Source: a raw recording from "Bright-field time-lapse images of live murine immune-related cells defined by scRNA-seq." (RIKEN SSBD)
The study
The depositors filmed single live mouse cells in bright field, then isolated each with an automated cell picker and assigned its type by single-cell RNA sequencing. One set covers three cell lines (T cell, leukemia, hematopoietic progenitor), imaged as a mixture (inferred from the file name); the other covers primary blood CD4+ T, CD8+ T and B cells.

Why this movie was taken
It is one of many recordings made to pair a label-free movie with a sequencing-defined cell type, and was not chosen for any event. This cell was typed as the hematopoietic progenitor line. No treatment or stimulus is recorded; medium, temperature and substrate are unknown. Greyscale transmitted light, Nikon Ti2-E, 20x objective, one focal plane; brightness is optical contrast and depends on focus, not a reporter. 30 frames, 1 min apart, 0 to 29 min. The field is a 32 x 32 µm crop, enlarged 4x (0.08 µm per pixel as shown), with fixed contrast and no averaging. The crop appears re-centred on the cell in each frame (inferred), so travel cannot be measured. Any other cell in view is of unknown type.

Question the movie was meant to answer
What do the outline, size, internal texture and surface of this cell look like, and do they change over 29 min?

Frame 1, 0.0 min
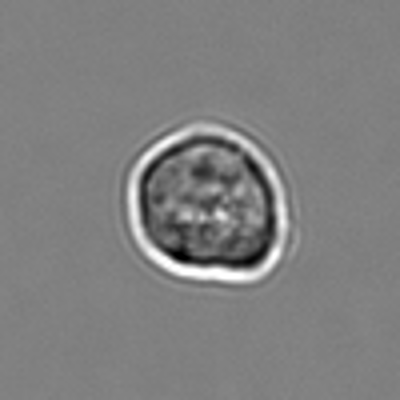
This is a single mouse hematopoietic progenitor-line cell, a blood precursor type that normally grows in suspension or weakly attached. In such cells generally, a large nucleus fills most of the volume, leaving a thin layer of cytoplasm with mitochondria, vesicles and granules. An actomyosin cortex under the membrane sets the shape: even tension rounds the cell up, while local weakening or actin assembly lets it bulge, ruffle or polarise. With no stimulus recorded, the movie probes what this cortex and the organelles do on their own over half an hour, in a cell whose identity was later fixed by sequencing.

Now the cell looks intact and mostly rounded, about 13.5 by 12 µm to the outside of its refracting rim, with a continuous, sharp edge and no blebs or long protrusions. It is not a perfect sphere: one side is flattened with a shallow indentation between two broad shoulders, and the opposite side comes to a blunt peak. This suggests that cortical tension is uneven, or that the cell is slightly deformed or weakly polarised; one frame cannot separate these. The interior is mottled with micrometre-scale grains, probably organelles overlying chromatin, but no nuclear border can be traced. No condensed chromosome plate or cleavage furrow is identifiable, so interphase is likely, though unproven.

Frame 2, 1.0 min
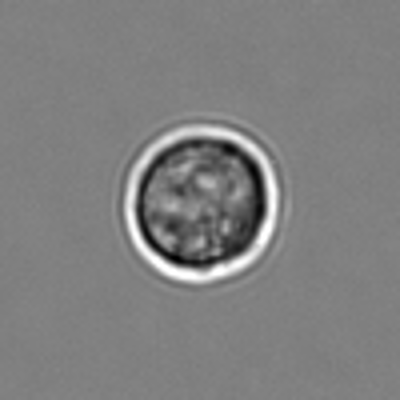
The cell has rounded up within a minute: the blunt peak, flattened side and broad shoulders have given way to a nearly circular outline about 12 µm across. The earlier asymmetry was therefore a temporary deformation rather than a fixed shape. The likeliest cause is that the actomyosin cortex evened out its tension, pulling the corners in; losing a weak contact with the substrate could have the same result. The projected area looks slightly smaller, as expected if a somewhat spread cell became more spherical at constant volume, though a small focus shift could also contribute. A shallow notch persists on the formerly flattened side, so the surface is not yet fully smooth.

The internal grains have a new arrangement, and few can be matched across the minute. Organelles probably shifted as the cell changed shape, but rolling of a loosely held cell would also bring a different face into focus, and could account for part of the outline change.

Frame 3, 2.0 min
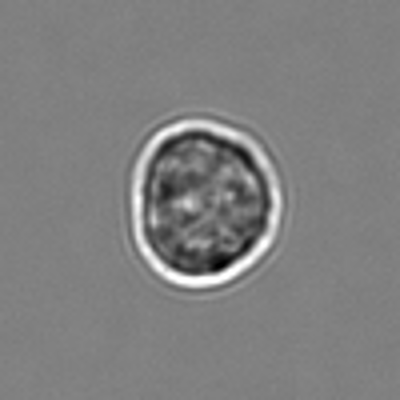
The progenitor did not stay round: within a minute it has lengthened to about 13.5 by 12 µm, with several gently flattened facets meeting at blunt corners. Its projected area is nearly unchanged, which fits redistribution of the same volume better than swelling or spreading. The rounding at 1 min therefore looks like one phase of a fluctuating shape, not a settled relaxation of the cortex. Probably actomyosin tension is shifting around the surface, drawing some stretches flatter while others bow out; a non-spherical cell turning over could give a similar outline.

The shallow notch is no longer visible, so it was either a short-lived fold that smoothed out or it rotated out of view. The edge remains continuous and free of blebs, and no stable front or tail has formed. The grains are again hard to match with those a minute earlier, which keeps both organelle movement and rolling possible.

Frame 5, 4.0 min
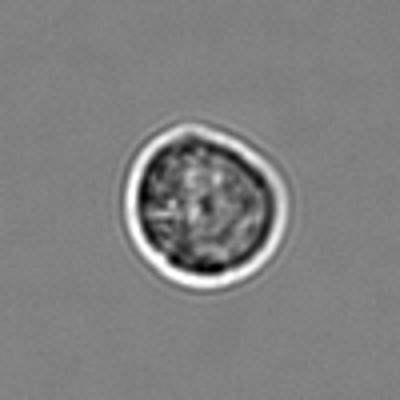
The progenitor's cortex keeps remodelling locally without committing to a front. By 3 min the cell, still elongated at nearly 14 by 12 µm, has a small notch indenting one flank. A minute later the notch has relaxed to a slight kink and the cell has shortened to about 13 by 12 µm, with a blunt peak on the roughly opposite side beside a long flattened facet. Projected area changes little, so the cell is mainly redistributing its volume. Short-lived actomyosin contraction probably puckers one patch while cytoplasm is pushed out elsewhere, although rolling could also bring a fold or corner into profile. The return of a notch and a peak like those at 0 to 1 min suggests such features recur or rotate in and out of view.

At 3 and 4 min coarser, higher-contrast grains lie on the notched flank, with a smoother region opposite. This could be organelle-rich cytoplasm beside an off-centre nucleus, but no complete nuclear border is visible.

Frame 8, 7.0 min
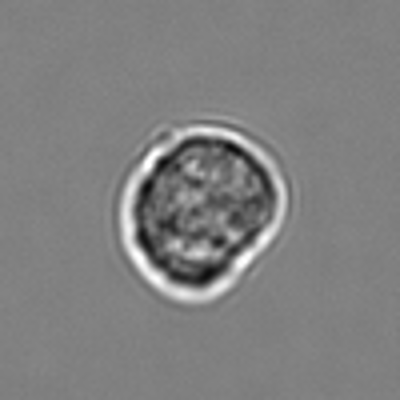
The progenitor's cortex first smooths, then deforms more strongly. By 5 min the peak has been absorbed into a smooth oval with one flattened flank, and at 6 min the cell is nearly round. Over the last minute a different flank, already slightly flat at 6 min, becomes a shallow concavity between two shoulders, while the neighbouring end swells into a broad lobe and the cell lengthens to about 14.5 µm. Actomyosin contraction along that flank is probably pushing cytoplasm into the lobe, although rolling could bring an existing fold into profile. The inward bend is one-sided, so it does not resemble a cleavage furrow.

Roughly opposite the concavity, a faint protrusion about 1 µm across stands outside the main edge, barely hinted at 6 min. It may be a small bleb or membrane ruffle, the first seen here, but attached debris is possible. Coarse grains now lie near the lobe, perhaps carried there by cytoplasmic flow; the nuclear border remains untraceable.

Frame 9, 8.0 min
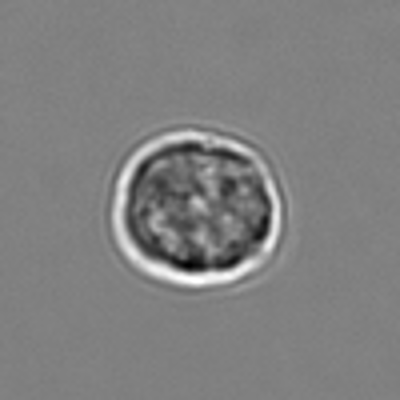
The progenitor's cortex has reversed the strong deformation within a minute: the lobe has drawn back, the concavity has filled out, and the cell is a smooth oval of about 13.5 by 12.5 µm with only a weakly flattened stretch. This argues against commitment to a rear or a furrow. Actomyosin tension probably evened out, letting cytoplasm flow back. The slightly smaller projected area fits a more spherical shape at constant volume.

The faint protrusion no longer stands clear; a similar small irregularity now interrupts the edge about 4 µm further round. A turn of the cell could have carried it there, but the internal grain pattern does not match the one at 7 min after any in-plane turn, so turning is not supported. Either organelles rearranged within the minute or the cell tilted and brought another face into focus. The small feature could be a ruffle, a retracting bleb or attached debris, and it need not be the same one. No nuclear border can be traced.

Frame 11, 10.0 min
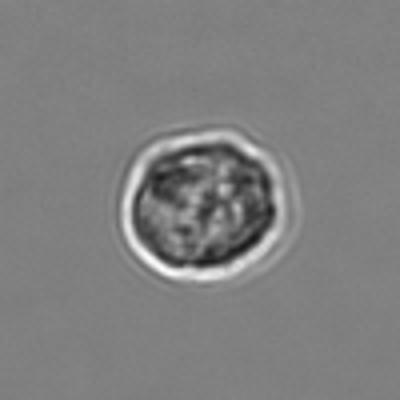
The progenitor's cortex goes on reshaping locally while the cell's contents keep their orientation. By 9 min one flank has straightened into a facet ending at a blunt corner, and a minute later the facet bows out again. On the roughly opposite side, smooth at 9 min, a shallow dent forms beside a blunt shoulder, probably through shifting actomyosin tension. Overall size falls only slightly, to about 13.5 by 12 µm, so there is no sign of swelling or sustained spreading.

Between 9 and 10 min the internal grain pattern persists more clearly than in earlier minutes, and matches best with almost no turn, less than about 10°. The interior therefore neither mixed freely nor rolled far in this minute. That makes the lost corner and the new dent more likely to be real changes of the surface than existing features carried into profile.

The small edge irregularity is gone by 9 min, which fits a brief ruffle or bleb.

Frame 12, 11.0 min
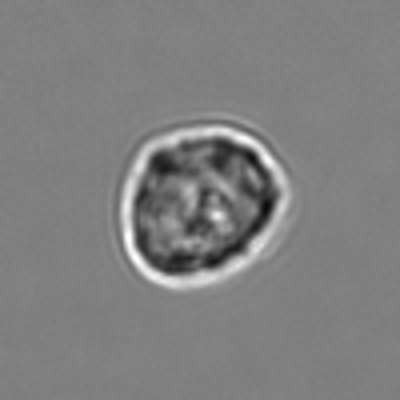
The progenitor's cortex has filled out the shallow dent formed a minute ago and drawn the neighbouring side into a blunt peak between two flattened flanks, giving a rounded-triangular outline of about 14 by 12.5 µm. Actomyosin tension probably straightened the two flanks and pushed cytoplasm into the corner between them; local actin assembly at the tip could do the same. The peak has no thin sheet or extension, so this is at most weak, momentary polarisation, like the peaks at 0 and 4 min. A faint fringe does lie outside one of the flanks beside it. Projected area rises by nearly a tenth, perhaps through mild flattening, tilt or a focus shift, rather than real growth in one minute.

The grain pattern matches that of a minute earlier only in part, and best after a turn of about 20° in the focal plane. A modest turn is therefore possible, along with internal rearrangement, but the match is not strong. A straight pale streak beside a smoother patch might be part of a nuclear edge or fold, but no closed border follows from it.

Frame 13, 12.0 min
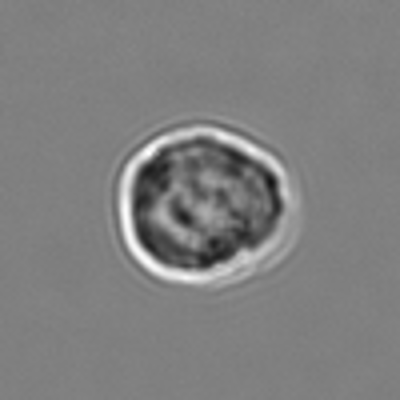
The progenitor appears to be pushing out a thin margin along one flank while its corner relaxes. The sharp peak at 11 min has broadened into a blunt end, leaving an oval body of about 13.5 by 12.5 µm. On the adjoining flank, where a fainter fringe was already present at 11 min, a faint band up to about 1 µm wide now lies outside the dark cell body, with a small kink at its base. Its low contrast suggests thin, organelle-poor cytoplasm, probably an actin-driven ruffle or narrow lamella, or a shallow bleb. A tilted, out-of-focus edge could look similar, although the ordinary diffraction ring stays closer to the cell elsewhere.

The compact bright grain and straight streak are gone, and a dark grain beside a curved pale band has appeared, which weakens the idea that the streak marked a stable nuclear fold. The rest of the grain pattern still partly matches the one at 11 min without a turn, so local organelle rearrangement is likelier than a large roll, and the new margin is more likely a real outgrowth than another face coming into view.

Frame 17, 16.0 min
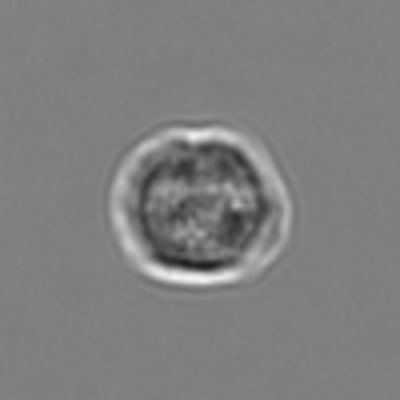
The progenitor has extended the thin margin begun at 12 min and kept it on roughly the same flank for four minutes, longer than most of its surface features so far. At 13 min the band gains a distinct outer edge. By 14 min it reaches about 1.5 µm wide and runs further along the cell, with a second separated margin on the opposite side. By 15 min it has shortened to a crescent beside a blunt peak, and the crescent remains at 16 min. With the margins out, the whole outline covers about 145 µm², against about 126 µm² at 10 min.

This weakens my tilted-edge alternative. Blebs in other cells expand for 10-30 s and retract over 1-2 min (PMC4632591), so an actin-supported lamella or fold is likelier, though successive blebs are possible.

At 16 min a rounder, granular core about 10 µm across sits inside a broader pale rim, with a small new notch in the edge. Organelle-rich cytoplasm may be gathered around the nucleus inside a thinner margin. The core's border need not be nuclear, and the rim's dimness means little because contrast has fallen across the whole image, background included.

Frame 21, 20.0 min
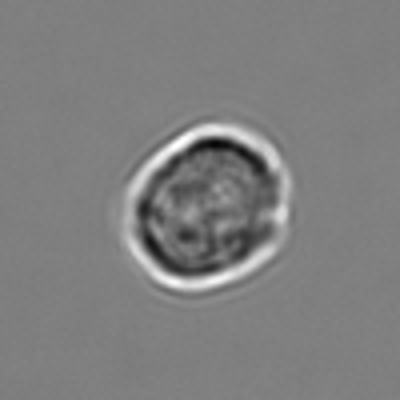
The progenitor carries thin margins on two opposite flanks, then largely draws both in. At 17 min the long-lived margin is a sharp crescent with a clear gap between its outer edge and an inner line. It shortens by 18 min, and at 19 min only pale lines just inside an adjoining stretch of edge remain. The opposite margin broadens and then resolves into a smooth shell about 1.5 µm wide. A minute later that shell is gone too, leaving an oval body of about 14.5 by 12 µm.

Smooth arcs outside a second inner edge suit membrane lifted off the cortex by pressure, with actomyosin later pulling it back. This weakens my preference at 16 min for a lamella: successive blebs now look at least as likely, though folds of a rolling cell remain possible and a focus change could hide a thin margin.

At 20 min the stretch where those pale lines lay shows a pale, organelle-poor patch beside a small notch. The flank of the long-lived margin may therefore not have settled, and could bulge again. Pale internal streaks at 18-19 min do not persist, so no stable nuclear border emerges.

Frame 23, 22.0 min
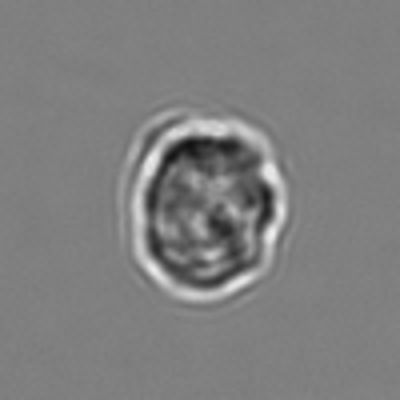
The progenitor has pushed out the flank that looked poised to bulge at 20 min, then partly drawn it in, while its contents turned in the focal plane. At 21 min this flank is an angular, organelle-poor margin notched at its corner, with pale inner lines separating it from the granular body. Its straight edges suit a membrane fold or actin-supported sheet better than a pressure-rounded bleb, so both mechanisms may operate. By 22 min it is a lower bulge about 5 µm wide between two notches, probably where the cortex contracts or the membrane folds.

Opposite, on the side that carried the shell at 19 min, a smooth crescent reaching about 1.5 µm beyond the body appears at 21 min and persists, so margins on two sides again coexist. The body lengthens to about 14.5 by 12 µm.

The grain pattern is retained but turns by about 20° in each of these two minutes, in the same sense. One notch at 22 min lies roughly where that turn would carry the notch of 20 min, so surface and contents may have turned together. The crescent instead shifts the other way round the cell, so it was probably re-formed or spread along the edge rather than carried. No nuclear border can be traced.

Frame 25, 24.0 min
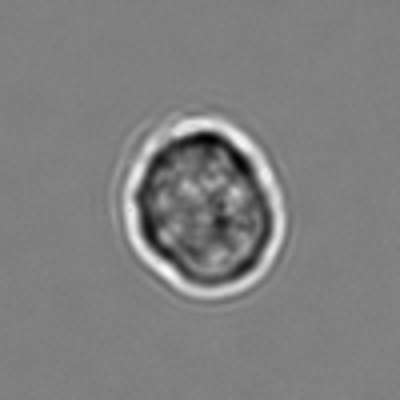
The progenitor's cortex pinches the bulging flank, then smooths it, reabsorbing both surface margins. At 23 min one notch sharpens around a compact, refractile spot about 1 µm across, beside a pointed corner, while the second notch opens into a straight facet. Actomyosin contraction probably folded the membrane tightly there; a tiny bleb or attached particle could look similar. By 24 min spot, notch and corner are gone, and the flank is gently convex.

The opposite crescent fades at 23 min and is only a faint fringe at 24 min, hard to separate from diffraction. Next to this flank, a new shallow concavity appears, so contraction may have shifted rather than stopped. The body, about 14.5 by 12 µm, shows no net spreading.

A dark cluster stays slightly off-centre across all three frames, though its shape changes. If it is one structure, local reshaping explains the smoothing better than a large roll, and the turn suggested at 22 min did not continue far.

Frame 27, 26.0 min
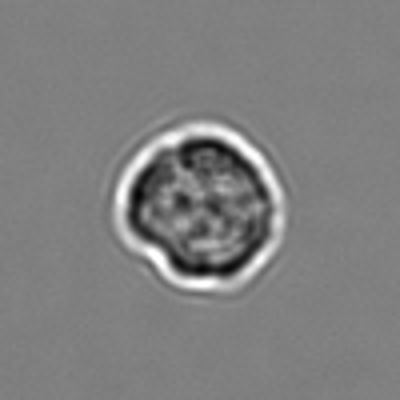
The progenitor's cortex relaxes briefly, then contracts at two separate sites. By 25 min the cell has shortened from about 14.5 by 12 µm to 14 by 13 µm, its shallow concavity has almost straightened into a facet, and a blunt peak has formed at one end. A minute later the same flank bends in more deeply, so this patch probably kept or quickly regained its actomyosin tension.

A second indentation, about a third of the way round the cell, shows as a dark, cleft-like line running 1-2 µm inward beside a paler patch, while the flank between the two bows out. Cytoplasm was probably squeezed into that flank, with the cleft marking a membrane fold at its border. The indentations do not face each other, so they do not resemble a cleavage furrow.

The off-centre dark cluster can be followed plausibly to 25 min, but several dark grains replace it at 26 min; organelles rearranged or the cell tilted. The nucleus still has no traceable border.

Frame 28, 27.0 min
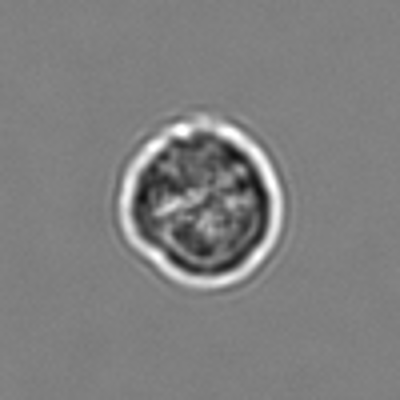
The progenitor's two indentations both partly relax within a minute. The indented flank stays in place but becomes shallower, and the cleft a third of the way round the cell opens out, leaving a rounder body of about 13.5 by 12.5 µm. Actomyosin tension has probably evened out, letting cytoplasm flow back. The slightly smaller projected area fits rounding at constant volume.

Where the cleft met the surface, a small, low-contrast tip now interrupts the edge, about 2 µm wide and less than 1 µm high, beside a compact refractile spot. This recalls the spot and pointed corner at 23 min. A membrane fold may be unfolding into a ruffle or small bleb, though a particle or a tilted fold could look similar.

Inside, a straight pale streak about 4 µm long has appeared, and the grains are rearranged. A pale arc follows the edge near the surviving indentation. It could be part of a nuclear border beneath thin cytoplasm, but it is not closed, and a diffraction fringe would also parallel the edge.

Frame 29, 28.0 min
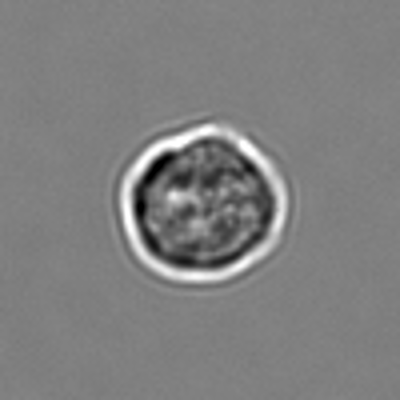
The progenitor turns by nearly 20° in the focal plane while the long-lasting indentation fills out, so that flank is now smoothly convex. The grain pattern is well retained through this turn, which runs in the opposite sense to the one at 20-22 min. The turn alone would only move the indentation round, so its loss is a real relaxation, probably of local actomyosin tension.

The same turn carries the former tip and refractile spot to about where a blunt corner now stands, as sharply refracting as the rest of the edge, with a shallow notch on one side and a straightened flank on the other. The membrane fold probably opened and cytoplasm filled it as neighbouring cortex contracted. Its merging into the cell outline makes a loose attached particle less likely. The body, about 13.5 by 12.5 µm, has a slightly smaller projected area, which fits further rounding or a small focus shift.

The straight streak is gone, and a compact bright grain beside dark clusters lies about where the turn would place it. It may be the shortened remainder of the streak, which was not a stable nuclear fold. A pale arc still follows part of the edge, but remains incomplete and could be diffraction rather than nuclear border.

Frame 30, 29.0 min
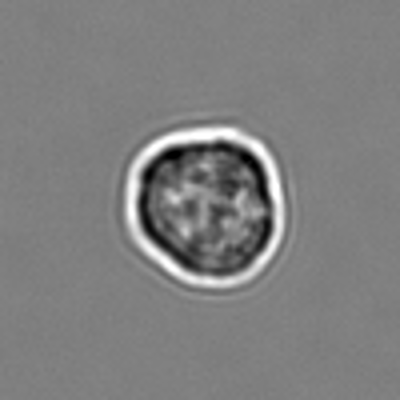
The progenitor keeps turning, by roughly another 20-25° in the same sense, while its blunt corner softens. A rounded shoulder now stands about where that turn would carry the corner, and the flank behind it is a broad, gently flattened stretch with a small kink, probably the former notch. The corner was therefore blunted and carried round rather than simply flattened in place. On another side, a previously convex stretch has straightened into a facet, so cortical tension probably shifted there. The body, about 13.5 by 12.5 µm, is nearly unchanged in projection.

The grain pattern is partly retained through the turn, less clearly than a minute earlier, so some rearrangement or tilt accompanied it. The pale arc beneath the edge is no longer distinct, and no nuclear border has emerged.

Over 29 min the cell repeatedly dented, bulged and rounded up, with thin margins lasting only minutes. It ended near its starting size, without sustained spreading, a lasting front or division: an active cortex with no visible commitment to polarity.

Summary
A cell like this holds its shape through an actomyosin cortex under the membrane. In cells generally, local contraction dents the surface, while pressure or actin assembly pushes it out elsewhere. This progenitor behaved as if that balance kept shifting. It began as a blunt-cornered body at 0 min, rounded by 1 min, and formed brief notches, facets and peaks through 6 min. At 7 min one flank bent in beside a broad lobe, and the cell was a smooth oval again by 8 min. Thin margins then dominated. One grew from 12 min and was clear until about 18 min; one on the opposite side was prominent at 17-19 min. Margins rose again on both sides at 21-23 min and had largely been drawn in by 24 min. Two separate indentations at 26 min relaxed by 28 min, leaving a compact body at 29 min. The contents turned in the focal plane at 20-22 min, and the other way at 27-29 min. Probably cortical tension moved around the surface, but tilting and focus changes could contribute. No division, lasting front or sustained spreading was seen.

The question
The movie answers this partly. Outline and surface are clear: the cell is round to oval or faceted, usually 12-14.5 µm across to the outside of its refracting rim, and changes within one minute. Compare the flattened side at 0 min, the concavity and lobe at 7 min, the thin margin at 12 min, the elongated body at 24 min and the compact body at 29 min. Projected area was about 122-138 µm² up to 11 min, rose to about 145 µm² while margins were out, and returned to about 130 µm²; volume is not measured. The interior stays mottled with micrometre-scale grains. In several minutes the pattern is retained, turned or not; in others it is replaced, and one focal plane cannot separate organelle movement from tilting. No complete nuclear border is visible. One cell cannot show whether this behaviour distinguishes progenitors from the other types. Three other progenitor recordings differ among themselves: one cell also dents and rounds up repeatedly, one keeps a narrow lobe, and one starts lumpy and then stays round.

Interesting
1. Thin margins outlast most dents, especially at 12-17 min. They could be actin-supported folds or successive blebs. I am fairly sure the margins are real, because they have their own outer edge and add area, but unsure of the mechanism. Their dimness is weak evidence, since the whole image loses contrast then. Image membrane and F-actin together every few seconds: a new bleb should initially lack cortical actin. Then inhibit Arp2/3 or myosin II.

2. The grain pattern turns by about 20° per minute at 20-22 min and about as fast in the opposite sense at 27-29 min. A notch and a corner lie roughly where these turns would carry them, but the crescent at 21-22 min shifts the other way. Confidence is good that the contents turned, lower that the whole surface did, and the cause is unknown; a loosely held cell could simply be nudged. Track surface beads, labelled nucleus and mitochondria in fast 3D.

3. Indentation returns to one flank at 24-26 min, persists more weakly at 27 min and is gone at 28 min. A contractile patch may survive brief relaxation. Confidence is moderate that the dent recurs, low that the same cortex is responsible. Image myosin light chain with surface landmarks, and test whether myosin II inhibition removes the dents.

